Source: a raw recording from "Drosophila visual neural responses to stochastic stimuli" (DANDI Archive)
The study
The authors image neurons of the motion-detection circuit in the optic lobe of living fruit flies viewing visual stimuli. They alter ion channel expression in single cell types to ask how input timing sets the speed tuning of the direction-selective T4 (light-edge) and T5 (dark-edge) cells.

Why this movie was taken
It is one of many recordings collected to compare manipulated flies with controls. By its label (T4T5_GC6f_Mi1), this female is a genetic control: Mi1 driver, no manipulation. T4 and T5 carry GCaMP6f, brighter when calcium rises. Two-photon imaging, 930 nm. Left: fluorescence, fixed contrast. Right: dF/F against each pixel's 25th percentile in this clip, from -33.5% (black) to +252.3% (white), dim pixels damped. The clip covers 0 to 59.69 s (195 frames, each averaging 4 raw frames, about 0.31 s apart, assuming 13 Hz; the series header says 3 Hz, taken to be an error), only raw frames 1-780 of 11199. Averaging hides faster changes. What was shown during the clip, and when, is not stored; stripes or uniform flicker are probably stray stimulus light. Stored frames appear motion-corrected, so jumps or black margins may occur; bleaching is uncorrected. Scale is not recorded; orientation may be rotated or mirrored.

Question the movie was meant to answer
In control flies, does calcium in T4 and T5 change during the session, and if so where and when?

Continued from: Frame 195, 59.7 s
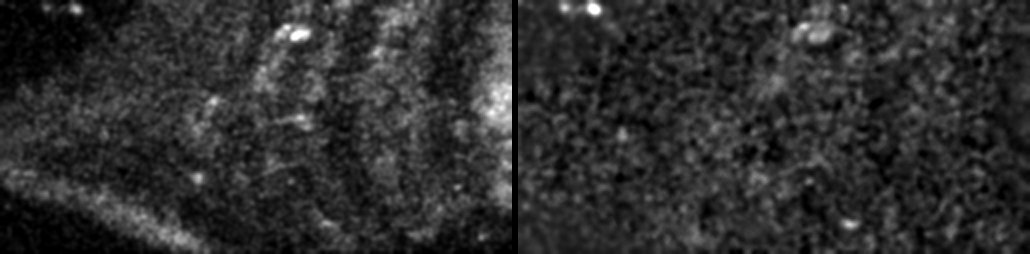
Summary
T4 and T5 compare inputs from neighbouring points in space with different delays, so a light edge (T4) or dark edge (T5) excites them best in one direction. In other work, their terminals form four direction-specific lobula plate layers (PMC5582866). The curved bands here may be such layers, but I could not identify them.

An even glow, present in the tissue-free area too and so probably stray display light, rises from about 9 to 13 s, falls from 22 to 27 s, rises from 33 to 37 s, falls from 44 to 51 s and rises again from 58 s. T4/T5 calcium rises locally around each change. The strongest response crosses the field from 10 to 13.8 s, from outside spots and edge band to the first band, then a chain of swellings in the band nearest the very bright region, peaking at 12.6 s. Both bands respond again at 32.9 to 35 s. As the light falls, mainly the second band responds: at 25 to 27 s, at 46 s, and at its lower end at 49.5 to 52 s. A last response begins at 58.5 s. While the light is steady, the bands rest.

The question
Yes: calcium in T4 and T5 very probably changes, in brief local episodes at five light changes, mostly in the curved bands, with outside spots and edge band joining. Signals fade in place over about a second, as GCaMP6f does. Other control flies from this study respond at about the same times in their recordings, which unrelated brain movements would not explain; small depth shifts may still add to single neurites. In other work T4 and T5 hardly respond to full-field flashes (PMC13211874), so moving edges are the likelier drive than flashes. No sustained, layer-wide response appears. The clip covers only about 7% of the recording and lacks stimulus records, so it cannot give the whole session or T4/T5 tuning.

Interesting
1. The two light rises recruit structures in different order. At 10 to 13 s the edge band's end leads and the second band is late; at 33 to 35 s the second band leads and the edge band's end is last. At 58.5 s the first order returns. Probably the light edges move in different, perhaps opposite, directions. I am fairly confident of the order, less of the cause. Matching stimulus times would test it.

2. When the light falls, the second band responds much more than the first, while both respond when it rises. The bands may be layers with different preferred directions, or the dark edges may cross only part of the field. My confidence is low. Light and dark edges in four directions, with layers mapped, would separate these.

3. A streak of fibres in the tapering wedge brightens from about 41 to 44 s although the light is steady. It could be T4/T5 fibres with a local input too small to change the glow, or a bundle entering focus during a very slight shift. I cannot choose. Imaging with a calcium-insensitive red marker would decide.

